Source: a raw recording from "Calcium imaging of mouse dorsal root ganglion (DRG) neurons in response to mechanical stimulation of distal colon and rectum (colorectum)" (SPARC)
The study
Colorectum, spinal nerves and attached DRGs (T12 to S1) are kept ex vivo in 32–34°C Krebs solution. The collection was made to characterise how colorectal afferents respond to mechanical (distension, mucosal shear) and chemical stimuli, and where their cell bodies lie.

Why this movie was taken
One of many routine recordings, not chosen for what it shows. T12 DRG of a 22.8-week male, zymosan group (treatment not detailed). VGLUT2 sensory neurons express GCaMP6f, brighter when calcium rises. The stimulus, read from the file name, is probably graded colorectal distension (15 to 60 mmHg); onset times are not recorded. "Lyr2" may mean a second focal layer. Only a small share of a ganglion's neurons serve the colon. Top: widefield fluorescence, reduced in size. Bottom: same field, aligned, showing each spot's rise over baseline relative to its surroundings (black none, white 4%), lightly smoothed; it hides field-wide changes, and movement, focus shifts or debris can light it up. Rings or crescents there are probably dust. 175 frames, 0 to 34.8 s, one kept in 12, so brief events can be missed. Scale unknown.

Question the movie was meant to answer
Do any neurons in this ganglion change their calcium signal during the recording, and if so where and when?

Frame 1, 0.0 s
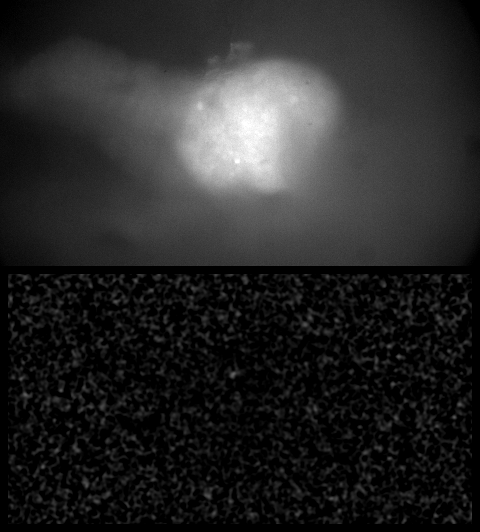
The T12 ganglion holds the cell bodies of sensory neurons whose axons run out to body wall and viscera and centrally to the spinal cord; only a few serve the colorectum. When the gut wall is stretched, mechanically gated channels in afferent endings depolarise them and start action potentials. In DRG neurons generally, spikes reaching the soma open voltage-gated calcium channels, and GCaMP6f brightens within a fraction of a second, then fades as calcium is pumped out or sequestered. Graded distension, if that is the stimulus, would probe which VGLUT2 neurons are recruited; zymosan is commonly used to sensitise such afferents.

Here the ganglion appears largely at rest. Its packed somata glow with baseline GCaMP6f, while the attached nerve or root is dimmer, consistent with thin axons carrying less indicator, though it also lies out of focus. A couple of compact cells outshine their neighbours without standing out in the change map, so they probably express more indicator or hold steadily higher calcium, perhaps through damage. One small spot in the central ganglion sits faintly above baseline, with a thin tail. It could be a neuron with slightly raised calcium, but slight tissue movement could produce it too; one frame cannot decide.

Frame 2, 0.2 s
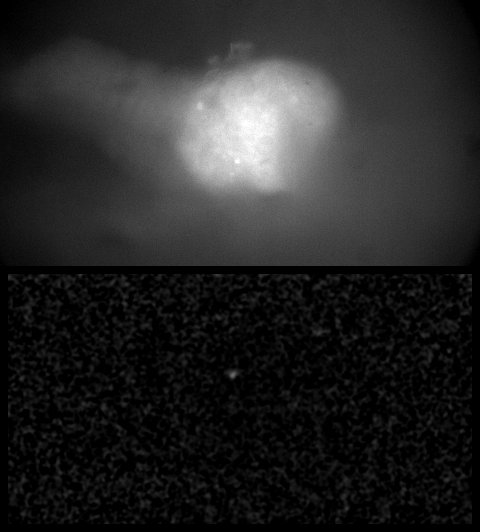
One small site in the central ganglion still stands above its baseline, and about as much or slightly more than before, while the rest of the neurons remain quiet. Because it persists in the same place over 0.2 s as a compact spot, random noise is now unlikely. The thin tail noted earlier has gone, so it was probably noise rather than a neurite.

A single soma holding slightly raised calcium would fit. In neurons generally, GCaMP6f fades over a few hundred milliseconds after a brief burst, so a signal that has not faded suggests continued firing, slow calcium clearance or a rise still under way. The rise is only about 1–2%, though, and no matching cell visibly brightens in the raw view, so a small steady shift of tissue or focus remains possible. Nothing here ties it to gut stretch; a clear rise and decay later would favour a neuronal response.

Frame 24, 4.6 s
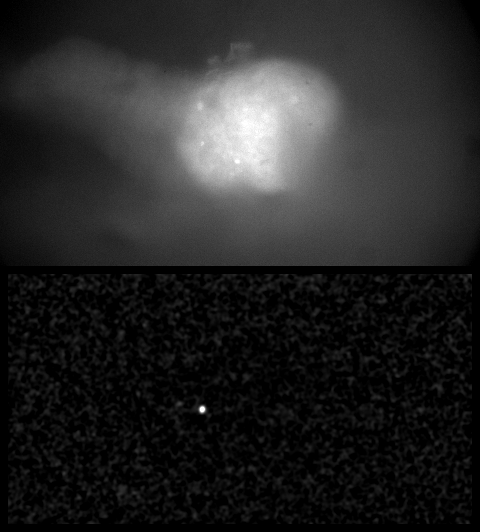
One neuron on the nerve-side flank of the ganglion has switched on, the first convincing calcium response here. It begins to brighten between 1.2 and 1.4 s and passes the 4% ceiling of the change map by 1.8 s. Behind that ceiling the raw view shows a peak roughly 24% above its surroundings at 2.4 to 2.8 s, then a partial fall to about 16% by 4.0 s, where it holds until 4.6 s. Nearby bright cells show no such change and the ganglion has not shifted, so this is not movement.

The rise within little more than a second fits spikes arriving fast enough for their calcium to add up. In DRG somata of a similar preparation a single spike gives a rise of about 3% or more that clears in 1 to 2 s (PMC6513768), so this needed a burst. The later shelf suggests that slower firing continues, though release from internal stores could add to it. Recruitment of a lone cell would suit a sparse colonic afferent, but nothing visible marks a stimulus and spontaneous or injury-driven firing fits as well.

The weak central site held near its opening level until about 2.6 s and has since faded to a trace. With the tissue still throughout, a neuron clearing a little calcium is now its likeliest origin.

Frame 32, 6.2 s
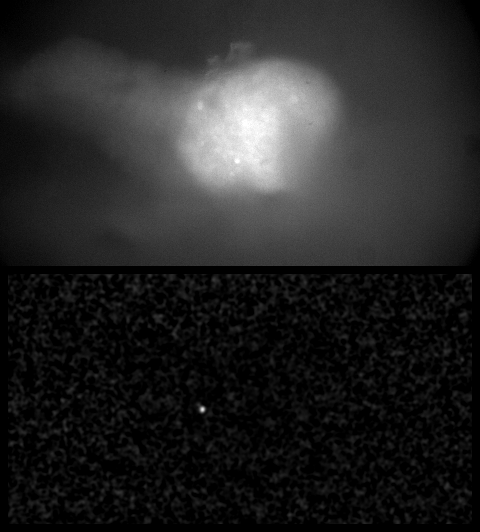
The active neuron on the nerve-side flank is now clearing its calcium. Its raw signal holds near 16% above its surroundings until 5.0 s, then more than halves, to about 7% at 6.2 s; the change map follows late, dropping below its 4% ceiling at about 6.0 s. A rise over about a second, a shelf, and a smooth fall at a fixed spot is the shape of a somatic calcium transient.

The abrupt end of the shelf probably means that the spikes sustaining it have stopped or thinned out, leaving membrane pumps, the endoplasmic reticulum and mitochondria to remove the load. The fall has a time constant of nearly 2 s. GCaMP6f itself can report faster declines, so this points to slow clearance from a heavily loaded soma or to firing that tapers off.

From about 5.8 s the whole ganglion is displaced by a barely measurable amount, as if something had begun to tug on its nerve. The neuron had already fired and begun its decline, so whatever causes this pull did not trigger it. No other neuron has joined it.

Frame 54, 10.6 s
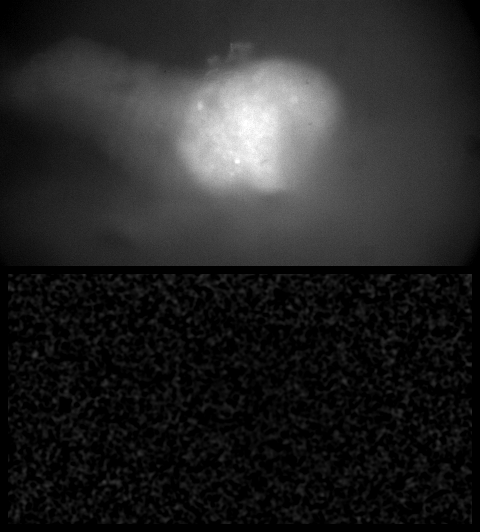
The responding neuron has almost finished clearing its calcium. Its signal falls from near the 4% ceiling at 6.2 s to roughly half that by 7.0 s, lingers as a weak spot at 7.6 and 8.4 s, and then trails off as a faint residue of about half a percent that has not quite gone at 10.6 s. The fall is quick at first, then slow, as expected when pumps and stores remove calcium faster at high load, with little or no new entry. A few last spikes could also stretch the tail, but no clear renewed rise is seen.

Most of the transient lasted about 7 to 8 s, and this near-complete recovery argues against a dying cell with calcium leaking in, though not against brief injury-driven firing. No other neuron responds, and the weak central site stays silent.

The ganglion stays very slightly displaced from 5.8 to about 10.3 s and then springs back, which looks like a brief, mild pull along the nerve. If this was a small distension of the gut, it recruited no visible neuron.

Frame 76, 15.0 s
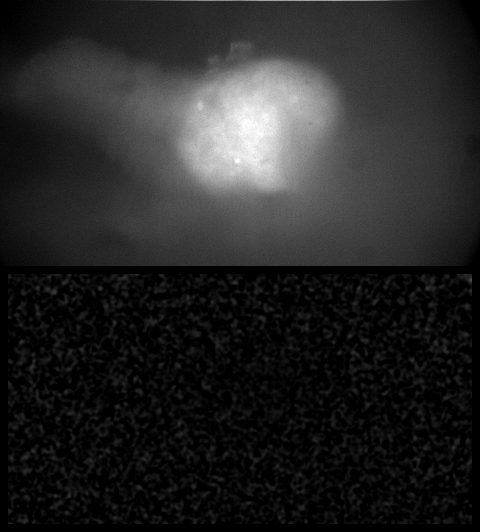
The ganglion returns to rest. The last residue of calcium in the nerve-side flank neuron is cleared by about 12.6 s, and the cell does not reactivate. The weak central site stays silent. The only other candidate is a faint spot close beside that site, on the side away from the nerve, seen for about half a second near 14.0 s: perhaps a single spike in one cell, but too weak to be sure. The compact bright cells hold steady without appearing in the change map, which still fits high indicator content or constant calcium rather than bursts.

The responder's silence means its transient was a single episode so far, not part of rhythmic bursting with a period of a few seconds.

From about 12.4 s the ganglion is again slightly displaced, a little further than before, and stays so at 15.0 s. A second, stronger pull of this kind would suit a stepped distension, but if that is what it is, it drives no strong, sustained firing in any visible neuron. Quiet here does not mean no spikes: out-of-focus glow from the densely packed ganglion dilutes small signals, so isolated spikes or deeper cells could go undetected.

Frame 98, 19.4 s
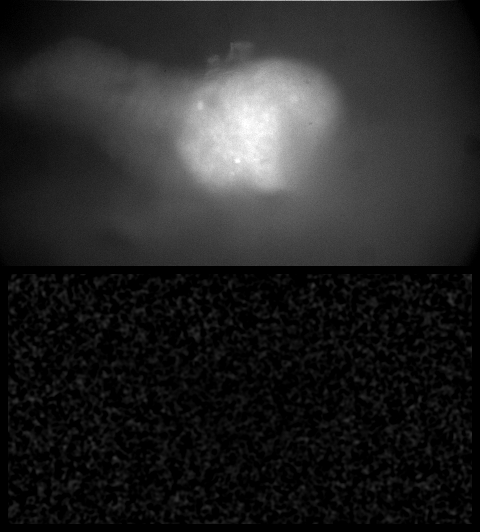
The ganglion remains almost entirely at rest from 15.0 to 19.4 s. The central site alone may be stirring: a spot of about 0.4% returns there at 18.8 s and just holds above the noise. A few spikes adding a little calcium would fit, but the tissue shifts at almost the same moment, so this is not yet secure.

The flank responder has been silent for about 7 s since its last residue cleared, so any repeating activity strong enough to see here would have to be slow. That fits a cell driven briefly by some outside event, but a rare spontaneous discharge would look the same. It argues against steady injury-driven firing in this cell.

The ganglion springs back to its starting position at about 16.8 to 17.0 s and is displaced again from 18.6 s, further than on either earlier occasion. Pulls of about 5 s that grow each time resemble the stepped distension published for this kind of preparation, with 5 s at each pressure (PMC6513768). A response shared evenly by the whole ganglion would be hidden by the change map, though the raw view shows no general brightening.

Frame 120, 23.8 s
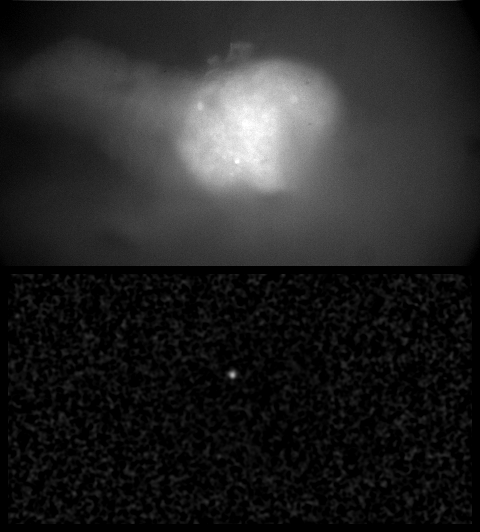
A neuron in the central ganglion is now loading calcium. Its signal builds from a faint start, is clear by 21.6 s and reaches nearly 3% above baseline at 23.8 s, its highest so far. It lies exactly where the weak site of the opening frames was, so that site was very probably this same cell at lower activity.

The climb takes 4 to 5 s, much slower than the flank neuron's rise of about a second. It probably reflects spikes arriving often enough for calcium to build up faster than pumps remove it. The ganglion stays displaced, and creeps further, from 18.6 to about 23.2 s, so the rise begins as this third pull begins. A stretch-sensitive afferent recruited only by the stronger pull would look like this; spontaneous firing that happened to start then could look the same. Movement does not explain the signal, because it is strongest at 23.8 s, after the tissue has sprung back to its resting place.

A fainter spot beside it, away from the nerve, shows from about 20.8 to 22.6 s and is gone by 23.8 s: perhaps a neighbouring cell briefly active. Deeper in the ganglion a weaker site flickers several times, most clearly at 23.6 s. The flank responder stays silent.

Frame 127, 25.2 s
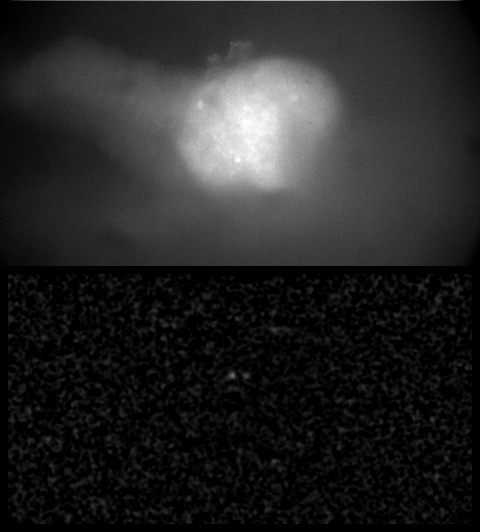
The central neuron has stopped loading calcium. Its signal drops from nearly 3% above baseline at 23.8 s to a low near 24.4 s, recovers a little by 24.8 s and sits near 2% at 25.2 s. The drop comes about a second after the ganglion was released from its third pull. Firing that thins out and briefly picks up again would fit, and the delay would leave time for calcium to start clearing.

A fainter neighbour, on the side away from the nerve, emerges by 24.4 s and persists through 25.2 s at about 1%. It lies where the brief spot appeared earlier, and the tissue is still until 24.8 s, so movement did not create it and a second active cell is likely. The two cells could share a stimulus. Coupling between neurons is another possibility: it becomes more common in DRG after colonic inflammation, though still in a minority of cells (PMC4602093).

Between 24.8 and 25.2 s the whole ganglion is pulled away again, abruptly and further than before. This looks like the start of a fourth, stronger step, but the pull's source is outside the view. Neither cell brightens with it so far. The flank responder remains silent.

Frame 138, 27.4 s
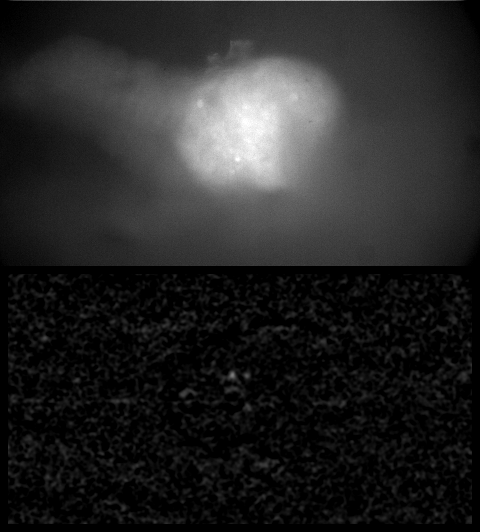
The central neuron keeps its calcium raised but shows no new surge. Its signal wavers around 2% above baseline, strongest around 27.0 s, and the fainter neighbour persists for most of the interval, clearest at 27.0 and 27.4 s. Calcium entry roughly balances clearance, as with continued low-rate firing. This fourth pull on the ganglion is already larger than the third, yet the central signal is no higher than before, so it does not simply follow the strength of the pull.

The ganglion is still drifting, however, and crescents now stand out below the central pair and toward the nerve. All arch the same way, toward the direction of tissue drift, as expected if fixed dust shadows slide off the tissue they had covered; they are not neurons. The central spot has also become less round, so its size in these frames is less secure than at 23.8 s, when the tissue lay at rest.

The small deeper site flickers again, near 25.8, 26.8 and 27.4 s, each time for well under a second. Repeats at one place favour brief spikes in a weakly active cell over noise, though dust nearby calls for caution. The flank neuron stays silent.

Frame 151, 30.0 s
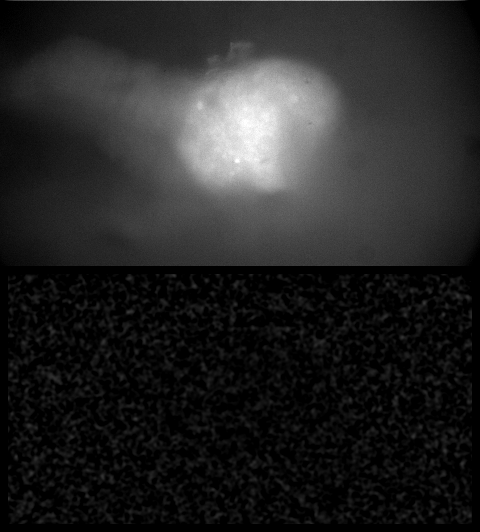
The central neuron is clearing its calcium. Its signal is strongest near 28.0 s, dims from 28.2 s and is only a trace by 29.6 s, and the faint neighbour is lost by about 28.8 s. The ganglion is still held, and even creeps a little further, while both fade, and the dust crescents stay nearly constant, so displacement alone poorly explains the loss. Spikes probably thin out and pumps and stores remove the load over a second or two. If the pull is a gut distension, the cell stopped firing before it ended. A subtle focus change could still contribute.

Between 29.6 and 30.0 s the ganglion springs most of the way back. The crescents and the last central trace vanish together, so that trace may have been movement rather than calcium. This hold lasted just under 5 s, like the earlier ones but with the largest displacement, as if the tissue were being released from a timed pull, perhaps falling gut pressure.

The small deeper site keeps flickering and is strongest at 29.4 s. Brief spikes in a weakly active cell could do this, but dust edges close by make these particular flickers uncertain. The flank neuron stays silent.

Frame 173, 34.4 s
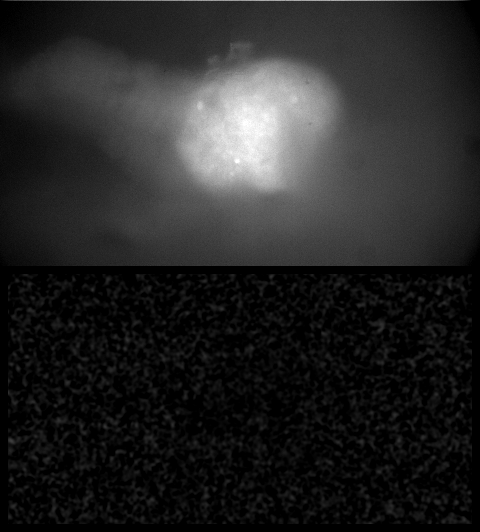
The central pair of cells has gone quiet, and only the small deeper site stays active. It flickers at about 30.6, 31.4 and 32.4 s, each time for about half a second and by less than 1%, then is silent from about 33.4 s. It lies well below the central neuron, at the place that flickered during the displacement. The tissue is now steady with no dust crescents, so movement explains these late flickers less well. Single spikes, each adding a little calcium that is cleared before the next, would fit a weakly active cell that is deep or out of focus. The signal is close to the noise, so this is probable rather than certain.

Its activity outlasts the pull on the ganglion by more than 2 s, so it is not tied to the pull being held; an after-discharge or spontaneous firing could both do this.

The central neuron stays at its baseline and its neighbour does not clearly return. The flank neuron has been quiet for over 20 s since its only transient. So far, then, the movie shows one large, rapid response, one weaker, slower one, and one or two faint candidates.

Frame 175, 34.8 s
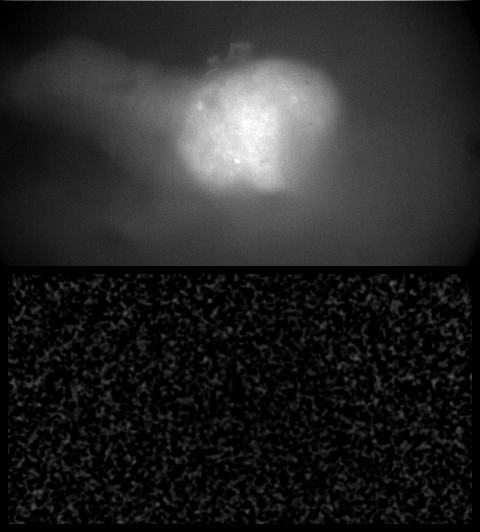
The ganglion ends the recording at rest, with no neuron rising above the noise from 34.4 to 34.8 s. The stronger grain in the last frame also covers the area outside the tissue, so it is noisier measurement and not calcium.

Over the whole movie the ganglion was displaced four times, for just under 5 s each and further each time: about 5.8 to 10.3, 12.4 to 16.8, 18.6 to 23.3 and 25.0 to 29.8 s. The published protocol for this kind of preparation is 15, 30, 45 and 60 mmHg for 5 s each (PMC6513768), so the gut's stretch was probably tugging on the nerve and marking its own timing.

On that clock, the flank neuron fired at about 1.2 s, over 4 s before the first step, so distension did not evoke it. The central neuron, already weakly active at the start, rose with the third step, stayed raised through the gap and faded during the fourth. That could be a high-threshold afferent. However, in a shear recording of the same ganglion a cell at this spot was active early, fell silent and rose again near 21 s with no such steps, so slow spontaneous bouts are at least as likely. Its neighbour and the deeper site remain weaker candidates.

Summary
Sensory neurons in the T12 ganglion relay signals from body wall and viscera. Spikes reaching a soma open calcium channels, GCaMP6f brightens, and pumps and internal stores then restore rest. Most visible neurons stayed quiet throughout.

One neuron on the nerve-side flank began loading calcium at about 1.2 s and peaked near 24% above its surroundings at 2.4 to 2.8 s. It held near 16% until 5.0 s, then cleared with a time constant of nearly 2 s, leaving a faint residue until about 12 s. This fits a burst of spikes, some slower firing and slow clearance. It did not fire visibly again.

A central neuron was weakly active for the first 3 s or so, fell silent, then rose from about 18.8 s to nearly 3% at 23.8 s. It wavered near 2%, faded from 28.2 s and was gone by 30 s. A neighbour glowed faintly at times between 21 and 28.6 s, and a deeper site flickered briefly and repeatedly until about 32.6 s.

The ganglion itself was displaced four times, by growing amounts, from about 5.8, 12.4, 18.6 and 25.0 s, each for just under 5 s. The recording ended at rest.

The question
Yes, at least two neurons changed their calcium signal. The flank neuron's transient, about 1.2 to 10 s with a faint tail, is certain. The central neuron is convincing too: its peak at 23.8 s came while the tissue lay at rest, and the same spot was active in three other recordings of this ganglion. Its neighbour is likely but weak, and the deeper site is probable. Deep, brief or ganglion-wide activity could be missed.

The movie does not record the stimulus, but the four displacements match the published 15, 30, 45 and 60 mmHg steps of 5 s (PMC6513768). They recur at the same times in the other distension recording of this ganglion and not in its two shear recordings. If they mark distension, the flank neuron fired over 4 s too early to be evoked by it. The central neuron rose with the third step, but whether stretch caused this remains open.

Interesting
1. The ganglion's own movement may report gut stretch, giving each recording an internal stimulus clock. Confidence is fairly high for this ganglion; a T13 distension recording from another animal showed no clear steps. Simultaneous pressure recording would test it.

2. The central neuron may discharge in slow bouts. In a shear recording of this ganglion it was again active in the first seconds, silent, then active from about 21 s, with no stepped displacement; in the second distension recording, probably at another focal depth, it was active only at the start and not during the later steps. This weakens, but does not exclude, a high-threshold distension response. Long unstimulated recordings, then repeated steps at shuffled times, would separate the two.

3. The largest response came from a cell that was probably not stretch-driven, so a bright transient during a distension recording need not mark a colonic afferent. Spontaneous discharge, perhaps favoured by inflammation or by dissection, is a guess. Comparing unstimulated ganglia from saline and zymosan animals would test it, and retrograde tracing from the colon would show whether the cell serves the gut.

